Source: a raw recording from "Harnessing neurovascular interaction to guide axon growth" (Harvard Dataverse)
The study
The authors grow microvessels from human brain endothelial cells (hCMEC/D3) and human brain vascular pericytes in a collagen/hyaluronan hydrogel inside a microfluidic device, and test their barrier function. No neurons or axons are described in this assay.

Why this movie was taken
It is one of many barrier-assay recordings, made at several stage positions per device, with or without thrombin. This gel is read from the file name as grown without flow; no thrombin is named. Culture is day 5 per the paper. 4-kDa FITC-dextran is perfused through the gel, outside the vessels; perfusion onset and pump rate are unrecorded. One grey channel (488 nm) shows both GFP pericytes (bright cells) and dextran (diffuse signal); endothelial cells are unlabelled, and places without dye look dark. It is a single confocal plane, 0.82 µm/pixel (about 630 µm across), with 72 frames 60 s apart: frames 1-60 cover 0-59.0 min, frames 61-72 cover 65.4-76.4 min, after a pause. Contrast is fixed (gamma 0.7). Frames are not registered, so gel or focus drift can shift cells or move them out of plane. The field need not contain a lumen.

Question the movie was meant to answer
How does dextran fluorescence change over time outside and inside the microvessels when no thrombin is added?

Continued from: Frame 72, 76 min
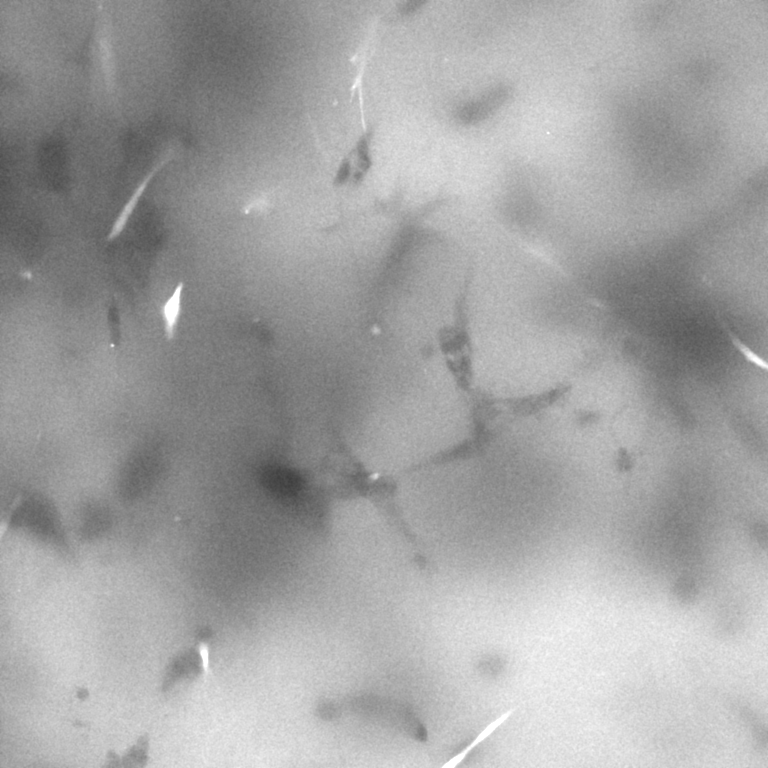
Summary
The gel holds endothelial cells, which form microvessels, and pericytes, which support them. 4-kDa dextran perfused outside the vessels should stay out of any sealed lumen. Dye reached the lower left first and the upper right last: gel reached half its 59-min brightness at about 10 min in the lower left, 14 min in the lower right, 18 min in the upper centre and 20 min in the upper right. That delay fits diffusion, perhaps with slow flow. Loading slowed steadily after 20 min and the gradient flattened, until by 56 min the upper centre matched the lower left and only the lower right stayed brighter. Across the pause the gel brightened about 5%, then levelled off to 76 min. A branching cell network and a darker compact body stayed dimmer than the matrix throughout. Cells on the left moved outward by roughly 20-32 µm, fast at first and then slowing, while the centre moved about 5-10 µm and the right edge hardly at all, so the gel stretched.

Several pericytes lost visible processes. A hooked cell right of the network faded by about 30 min, and the swollen cell's lower process shortened from about 65 to under 30 µm. Stretches of one slanted process went out of view and came into view at different points, so focal drift contributes, but retraction is not excluded. Times here follow the recording clock; note labels before the pause run up to 4 min late.

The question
The movie answers the question partly. Outside the cells, dextran fluorescence rises steeply to 20 min, more slowly to 59 min, and is flat from 65 to 76 min. Inside vessels, it gives no clear answer because no lumen is demonstrated. The network brightens, but from 20 to 76 min its darkest parts stay at roughly 0.6-0.7 of the adjacent gel. The compact body changes from about 0.4 to just under 0.5. A fraction that holds steady while the gel fills shows continued exclusion and no progressive equilibration in the network, as intact cells would produce. A solid cord or cell body would do the same, and out-of-focus dye could explain the brightening. Monolayers of hCMEC/D3 are only moderately restrictive because claudin-5 is low (PMC7449095), so some leakage of a 4-kDa tracer would not be surprising. Permeability cannot be calculated from this field, and it shows nothing about thrombin's effect.

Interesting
1. The network's upper arm and the body below the two long pericyte processes show pale compartments by 47-76 min. These could be vacuoles that took up dextran, early lumens, or folds around matrix; in collagen, endothelial cells build lumens by fusing pinocytic vacuoles (PMC7307772). The dark walls of the second body did not brighten as the compartments appeared, so a focal shift may simply have resolved it. Confidence is low. Z-stacks with a membrane marker, a larger dextran of another colour, and a macropinocytosis inhibitor would separate these.

2. Some pericytes lose visible GFP extent: the swollen cell's processes shorten, and the small branched cell beside the network shrinks to a spot by 76 min while a dark body there becomes clearer. Defocus is the leading explanation, with retraction, bleaching or damage possible. The loss is clear, its cause uncertain. Volumetric imaging with a second cytoplasmic dye and a viability dye, with and without illumination, would test it.

3. The left half of the gel stretches by roughly 10%, carrying pericytes and unlabelled cells together, and slows as dye loading slows. Another field named as the same sample stretches in the same direction with a similar time course, so a sample-wide cause such as swelling or perfusion pressure is likelier than pulling by local cells. Gel strain is likely, its cause unproven. Beads tracked with flow stopped, in cell-free gels, and with myosin inhibited would distinguish these.

